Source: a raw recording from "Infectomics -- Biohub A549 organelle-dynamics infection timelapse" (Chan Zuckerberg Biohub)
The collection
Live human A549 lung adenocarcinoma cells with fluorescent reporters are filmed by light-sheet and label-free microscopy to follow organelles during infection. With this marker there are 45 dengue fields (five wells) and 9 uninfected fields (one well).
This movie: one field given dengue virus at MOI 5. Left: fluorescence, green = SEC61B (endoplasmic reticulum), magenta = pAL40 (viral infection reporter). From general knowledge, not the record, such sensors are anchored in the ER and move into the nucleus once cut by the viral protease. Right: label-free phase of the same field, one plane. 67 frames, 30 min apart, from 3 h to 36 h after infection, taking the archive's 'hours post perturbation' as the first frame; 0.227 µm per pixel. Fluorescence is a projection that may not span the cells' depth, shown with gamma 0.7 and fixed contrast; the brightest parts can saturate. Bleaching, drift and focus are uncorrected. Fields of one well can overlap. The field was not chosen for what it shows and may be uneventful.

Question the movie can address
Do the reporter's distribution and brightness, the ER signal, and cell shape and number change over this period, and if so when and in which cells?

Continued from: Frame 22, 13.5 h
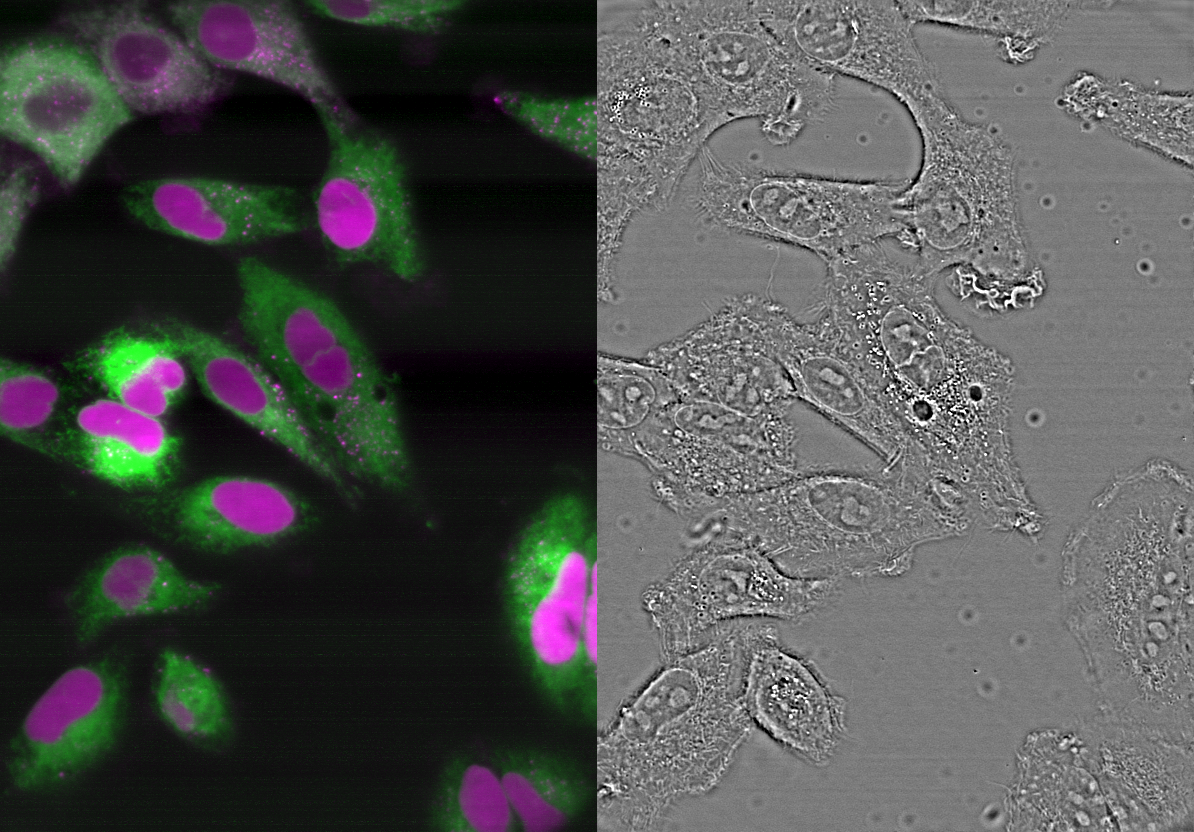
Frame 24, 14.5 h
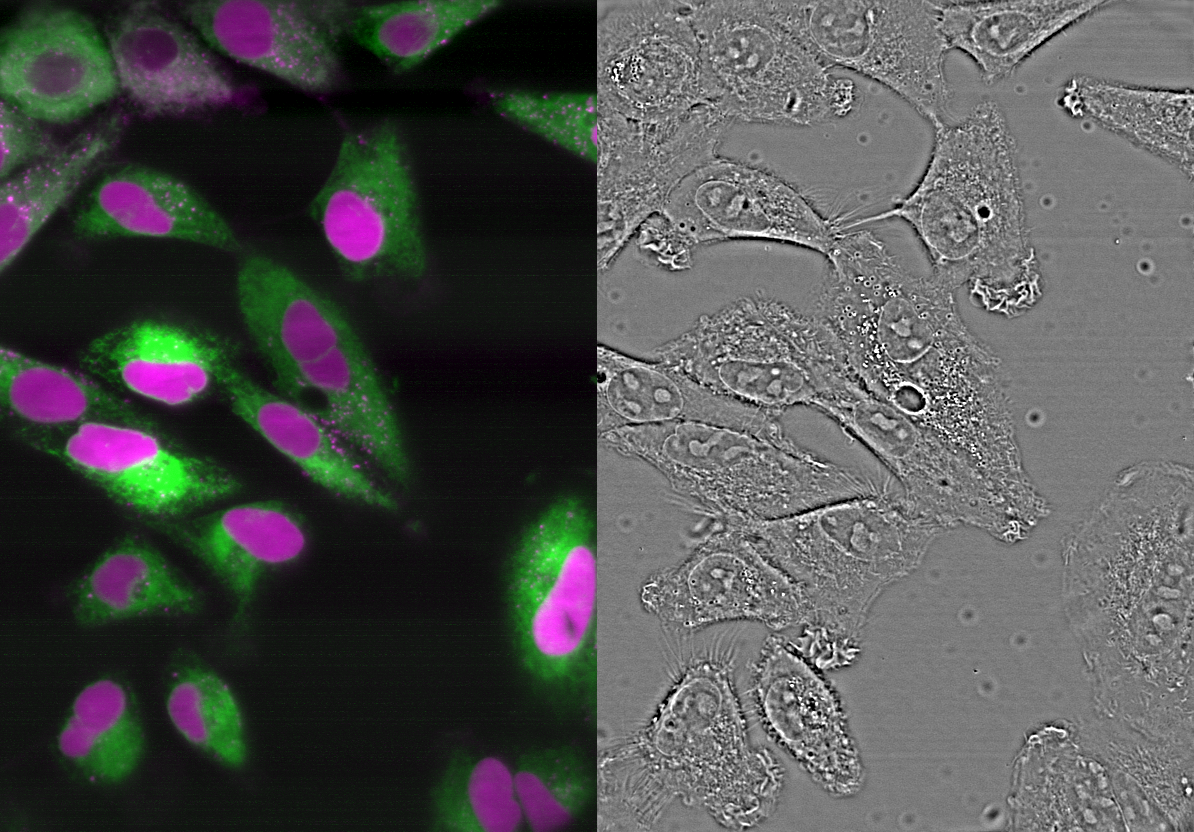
The small cell, the longest holdout among those I have tracked, now accumulates reporter in its nucleus. At 13.5 h pAL40 is faint and partly covered by SEC61B; it strengthens by 14.0 h and fills an evenly bright nucleus by 14.5 h, as the cell lengthens. Protease release and import are probable, although spreading may also bring the nucleus into the imaged depth. The broad upper-edge cell compacts yet its nucleus stays dim, so compaction alone does not produce a bright nucleus.

The bright daughters pull apart. The upper one's folded nucleus opens into a smoother, shallowly notched shape, favouring crowding and cytoskeletal force over lasting viral damage. Their peripheral ER remains reticular.

The binucleate cell has one vacuole from 14.0 h instead of two, and it is larger by 14.5 h: fusion is possible, but the smaller one could have collapsed. The fan-shaped and oval cells move apart, leaving thin tethers, so reporter-positive cells stay motile.

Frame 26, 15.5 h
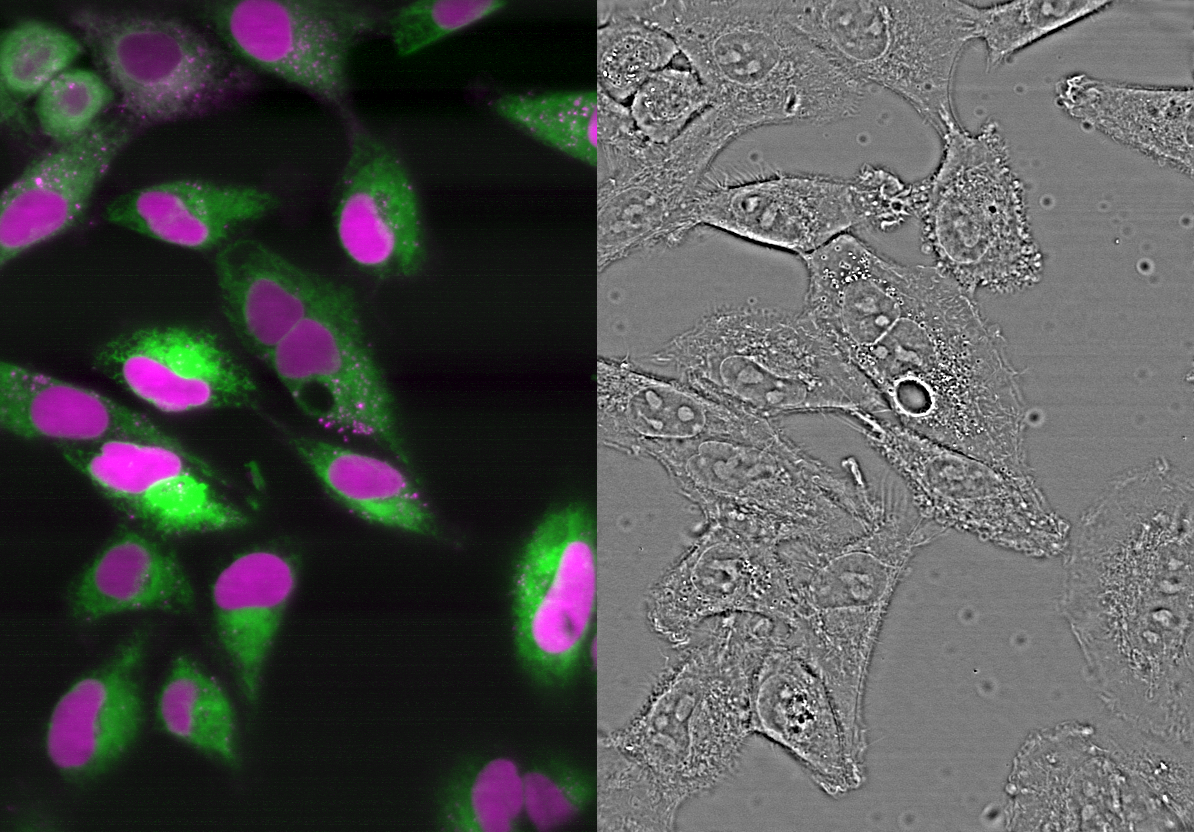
The broad upper-edge cell, the remaining holdout, divides. It is round by 15.0 h, with ER wrapped around a slit-like SEC61B-poor space that probably holds the chromosomes, and two small daughters lie side by side by 15.5 h. Its compaction at 14.5 h, which I treated as a thickness comparison, was therefore probably early mitotic rounding. The daughters' new nuclei show only weak pAL40, unlike the bright central cell's daughters, which refilled within about an hour. A smaller pool of soluble reporter in the mother would explain this, though import may still be incomplete.

The lower bright daughter's dense ER gathers into a rounder, sharper-edged mass with small dark gaps by 15.5 h. Early viral remodelling is possible, but centripetal packing during retraction is equally plausible; a SEC61B-positive sliver beyond its tip may be a folded or abandoned edge.

The binucleate cell's vacuole enlarges further while its nuclei stay pressed together and only moderately reporter-positive.

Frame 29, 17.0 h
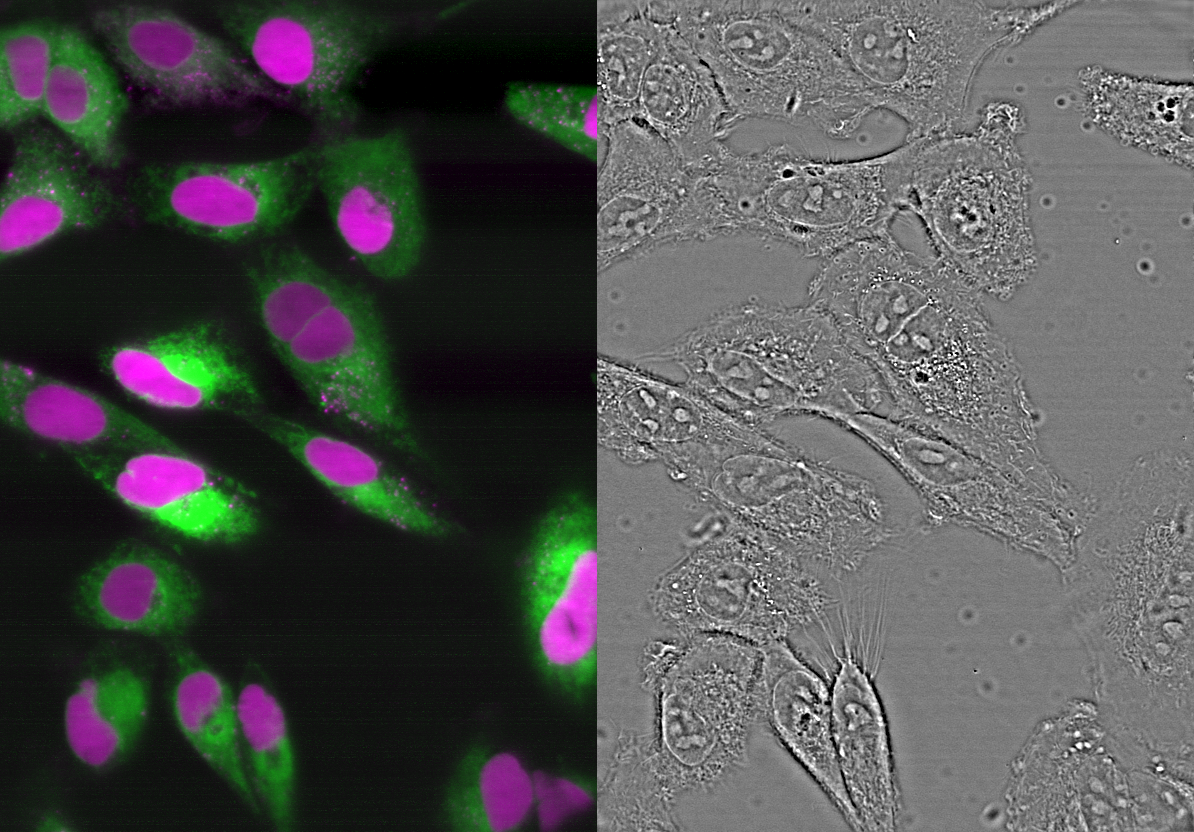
The upper-edge daughters finish rebuilding interphase nuclei and fill them with reporter. Their small, weakly labelled nuclei at 15.5 h enlarge and brighten to a moderate, even pAL40 signal by 17.0 h, as the cells respread. Their mother's nucleus never rose above its 3 h level before division, yet at least one daughter now holds about twice that concentration, so inheritance alone explains this poorly. New cleavage beginning around division is more likely, with import of any inherited reporter adding to it.

The binucleate cell's vacuole disappears between 16.0 and 16.5 h and SEC61B-positive cytoplasm fills the space, so it collapsed or emptied. The fan-shaped cell shows a vacuole at 16.5 h, then several smaller bodies beside or over a dented nucleus by 17.0 h. In such ruffling cells these may be macropinosomes; a viral cause is unproven.

The lower bright daughter's dense ER loosens into a reticular fringe as its front respreads, favouring reversible packing over viral remodelling; the detached sliver breaks into small pieces along its edge. The elongated, reporter-positive cell has moved below the cluster and detaches its rear by 16.5 h, leaving a fan of retraction fibres as it migrates. No cell visibly dies.

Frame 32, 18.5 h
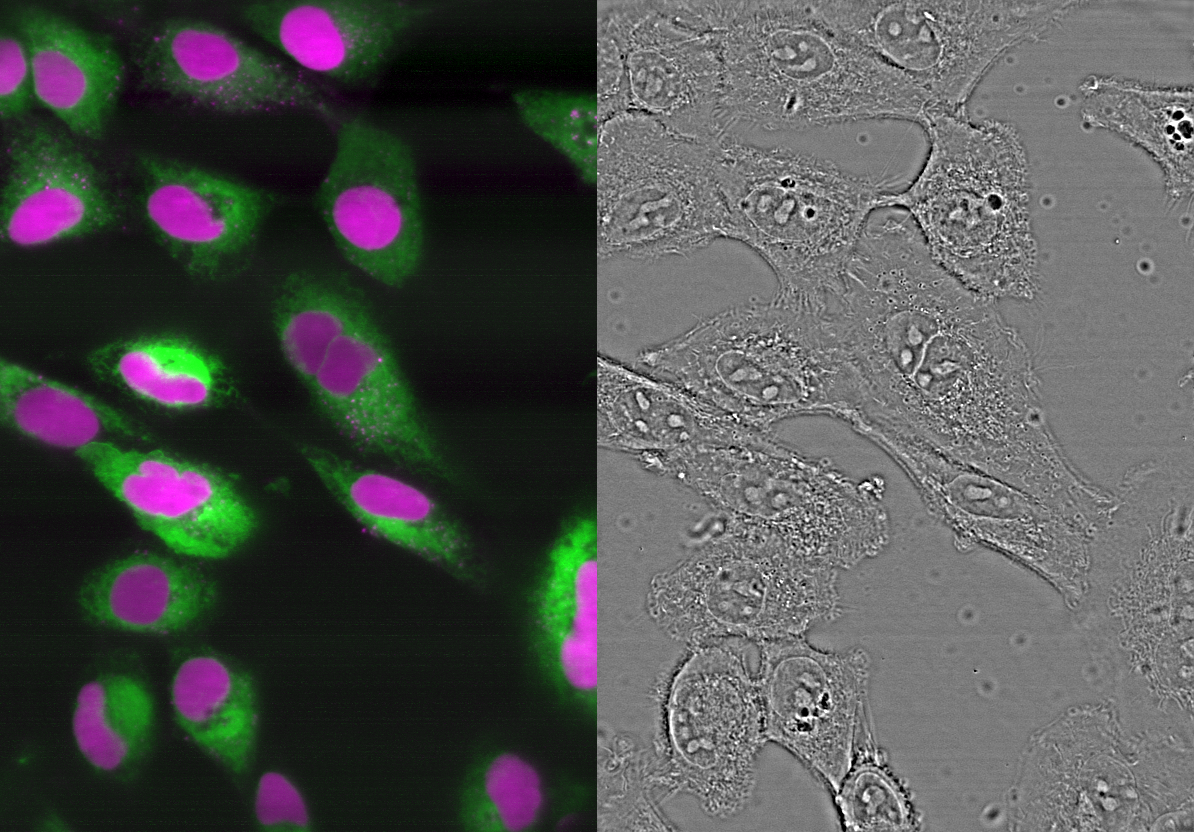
The two bright daughters now handle the same inherited ER in opposite ways. By 17.5 h the lower one opens its dense SEC61B mass into a broad reticular sheet as it spreads, while its nucleus becomes deeply lobed. The upper one contracts around a still-dense mass, and its nucleus bends into a crescent around it. Packing that follows cell spreading supports mechanical control over a fixed viral rearrangement, though phase and SEC61B cannot exclude replication membranes within the mass.

Vacuoles keep appearing and collapsing in reporter-positive cells. The fan-shaped cell's dented nucleus rounds out by 18.5 h. The oval cell gains vacuoles, one swelling beside the nucleus by 18.0 h and gone by 18.5 h. Such turnover fits macropinocytosis, unproven here.

The paired upper-edge daughters and their dim upper neighbour brighten further in nuclear pAL40, so reporter is probably still being released or imported there. The binucleate cell stays moderate. The migrating lower cell withdraws its tail and compacts, while its neighbour broadens. I see no death.

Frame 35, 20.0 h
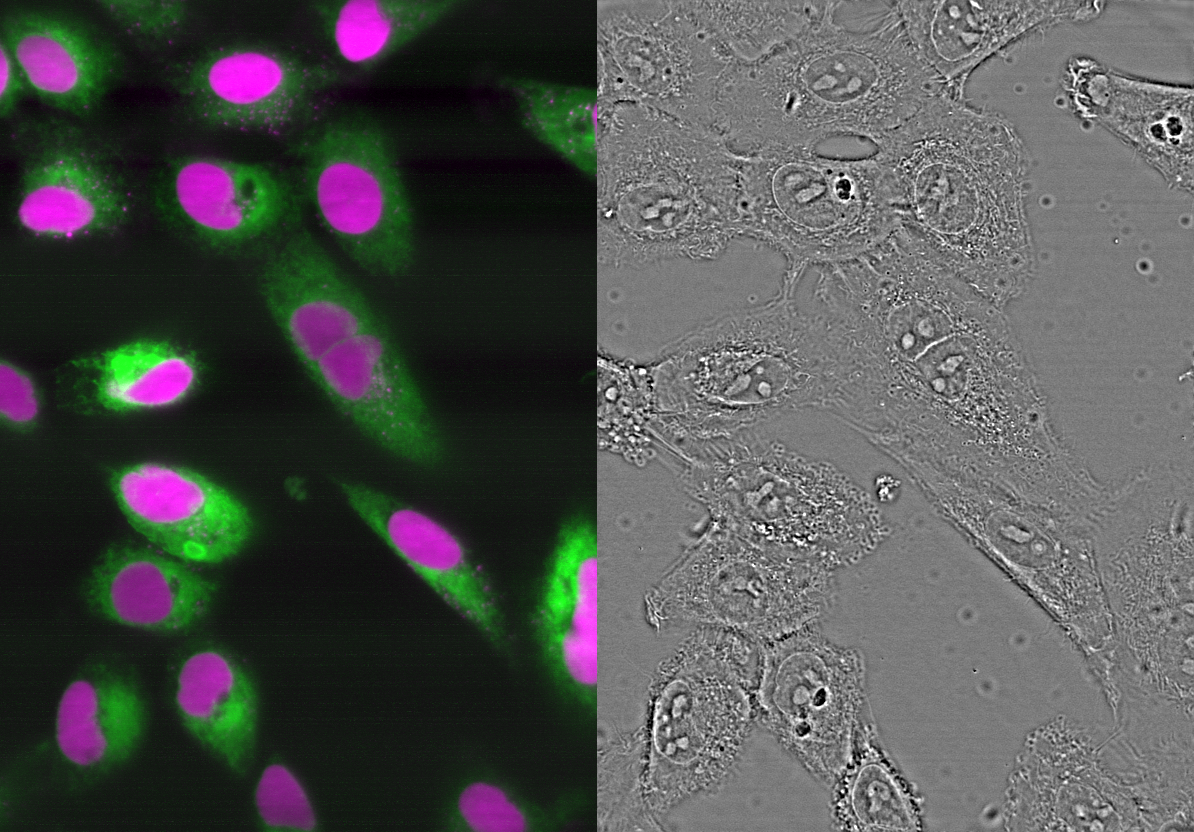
The two bright daughters reshape their nuclei as they repolarise. The lower one's lobed nucleus smooths to an oval by 20.0 h, while the upper one's crescent straightens at the cell's rear as reticular ER extends toward the other end. Their folds were therefore reversible, favouring mechanical control. In the lower cell, though, SEC61B forms a bright ring by 19.5 h that persists at 20.0 h. ER wrapped around a vacuole, an overexpression-induced whorl or virus-altered membrane could each produce it.

Reporter still accumulates in the cell above the oval one, whose nucleus brightens steadily without obvious shrinkage, while the binucleate cell stays moderate and its puncta gather nearer the nuclei. The fan-shaped cell loses its vacuole by 19.5 h; the oval cell's enlarges and dents its nucleus. Those two cells spread back together, narrowing the gap between them. A faint SEC61B-positive clump, already beside the lower daughter at 18.5 h, is left behind as the cell's edge draws away; it is probably shed cytoplasm. The left-edge cell contracts and becomes coarsely granular while leaving the field; its fate is unclear.

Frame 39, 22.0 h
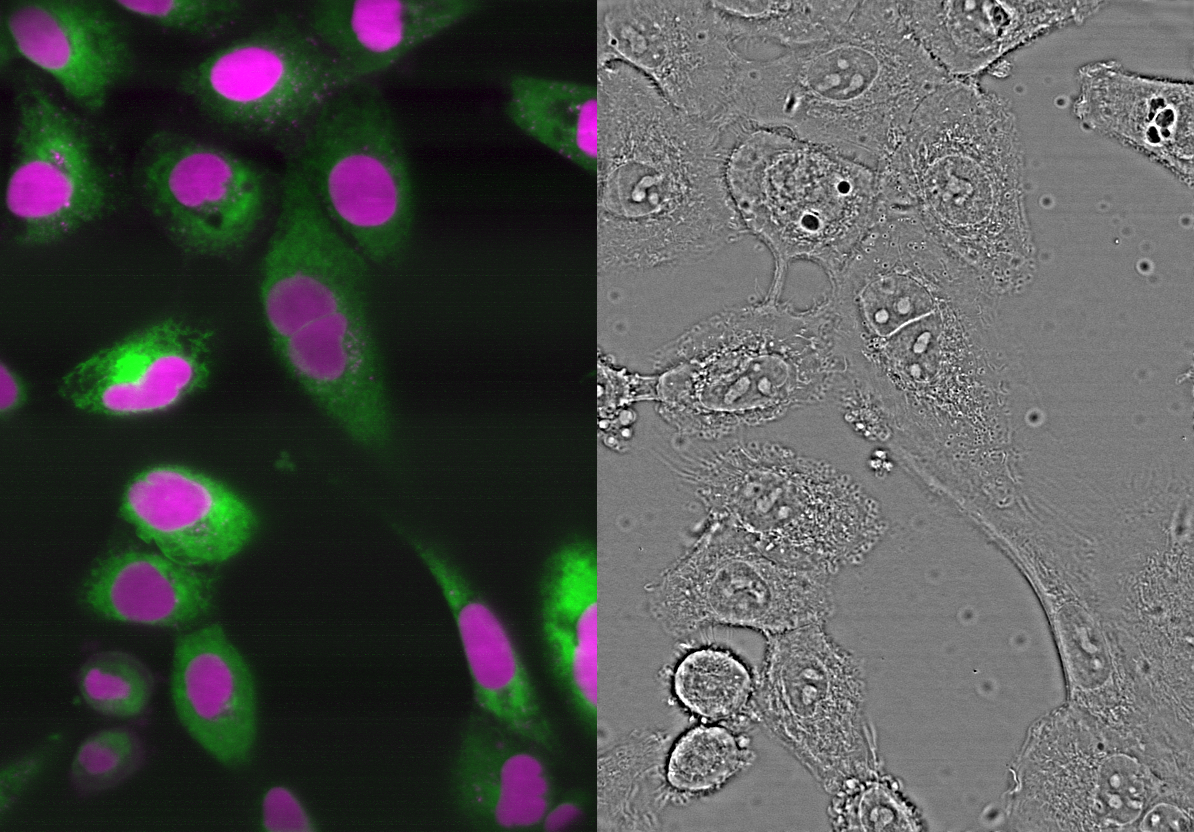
Another reporter-positive cell divides, at the lower left. Its curved, pAL40-filled nucleus is intact at 21.0 h. By 21.5 h the cell is round, phase shows a probable metaphase plate and pAL40 has dispersed through the cell, and by 22.0 h two daughters already reconcentrate it in small nuclei. Such rapid recovery fits re-import of inherited soluble reporter into resealed envelopes, so the probable protease signal still does not preclude division.

The lower bright daughter's SEC61B ring shrinks to a compact spot by 20.5 h, reappears faintly at 21.0 h and is gone by 21.5 h. A short-lived vacuole wrapped by ER now seems likelier than a stable viral structure. Its sister's nucleus bends and lobes again around the dense ER mass as the reticular network spreads, so this shape remains changeable.

Vacuoles also come and go: the divided cell's neighbour loses its own by 21.0 h and its dented nucleus rounds out, while the oval cell's two enlarge, then shrink by 22.0 h. The oval and fan-shaped cells both lose about a quarter of their nuclear pAL40 signal from 20.0 to 22.0 h, while several dimmer nuclei barely change; spreading, defocus or reporter loss could explain this. A spindle-shaped cell, earlier squeezed between the bright daughters and the binucleate cell, migrates away trailing a long tail.

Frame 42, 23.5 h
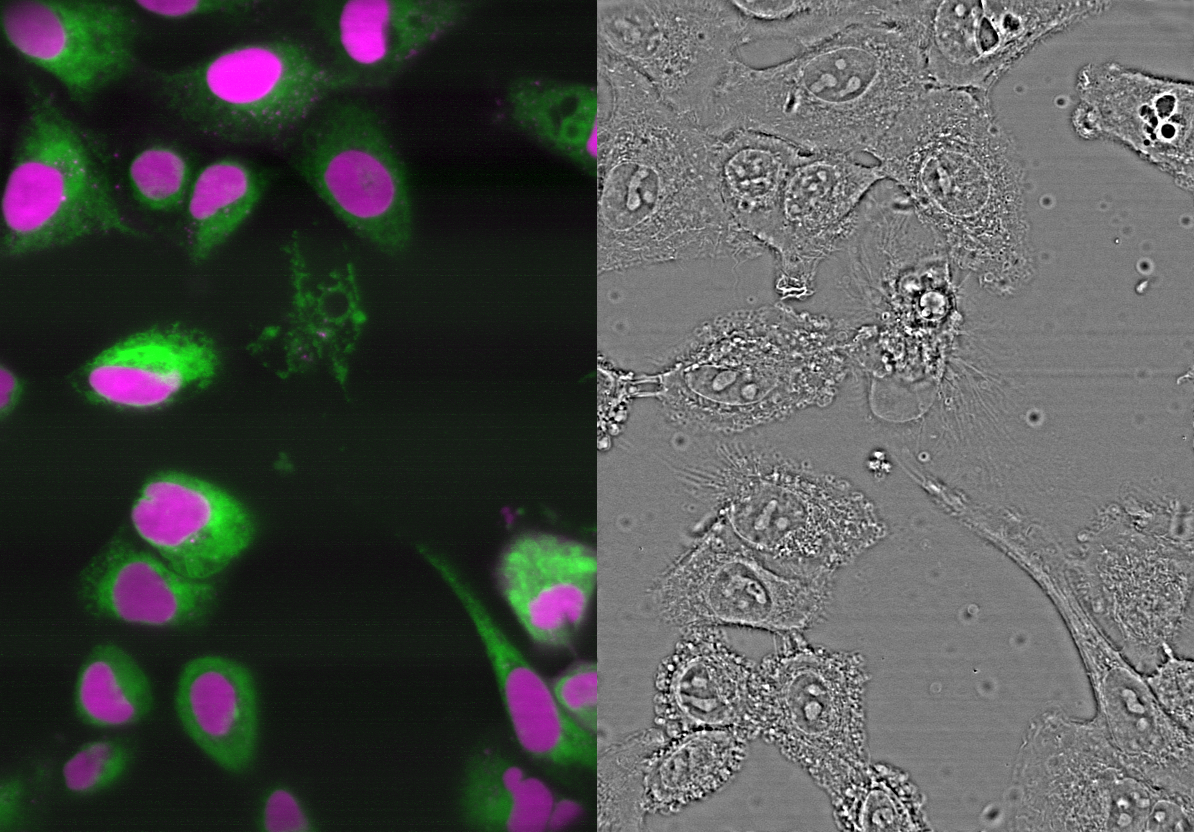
The binucleate cell dies, the first clear death I have seen. By 22.5 h it has contracted onto retraction fibres and blebs violently, while its two smaller nuclei still hold pAL40. By 23.0 h pAL40 dims there and appears in blebs poor in SEC61B; by 23.5 h the nuclear signal is gone and fragmented SEC61B membrane remains around an empty ring, with a thin-walled balloon beside it in phase. Soluble reporter probably leaked through ruptured membranes, whereas SEC61B stayed anchored in the ER. Apoptosis followed by lysis is plausible, but this cell was only moderately reporter-positive, so viral killing is unproven; its binucleate state could also have contributed.

Two reporter-positive cells divide meanwhile. Its neighbour, the oval cell, is round with dispersed pAL40 at 22.5 h and has two daughters at 23.0 h and reporter-filled nuclei by 23.5 h. The very bright edge cell, among the first to fill its nucleus, rounds and disperses its pAL40 by 23.0 h and is two reporter-filled daughters joined by a thin bridge by 23.5 h. Strong, long-lasting reporter release therefore does not block mitosis. The lower-left daughters respread, still blebbing, as their nuclei enlarge.

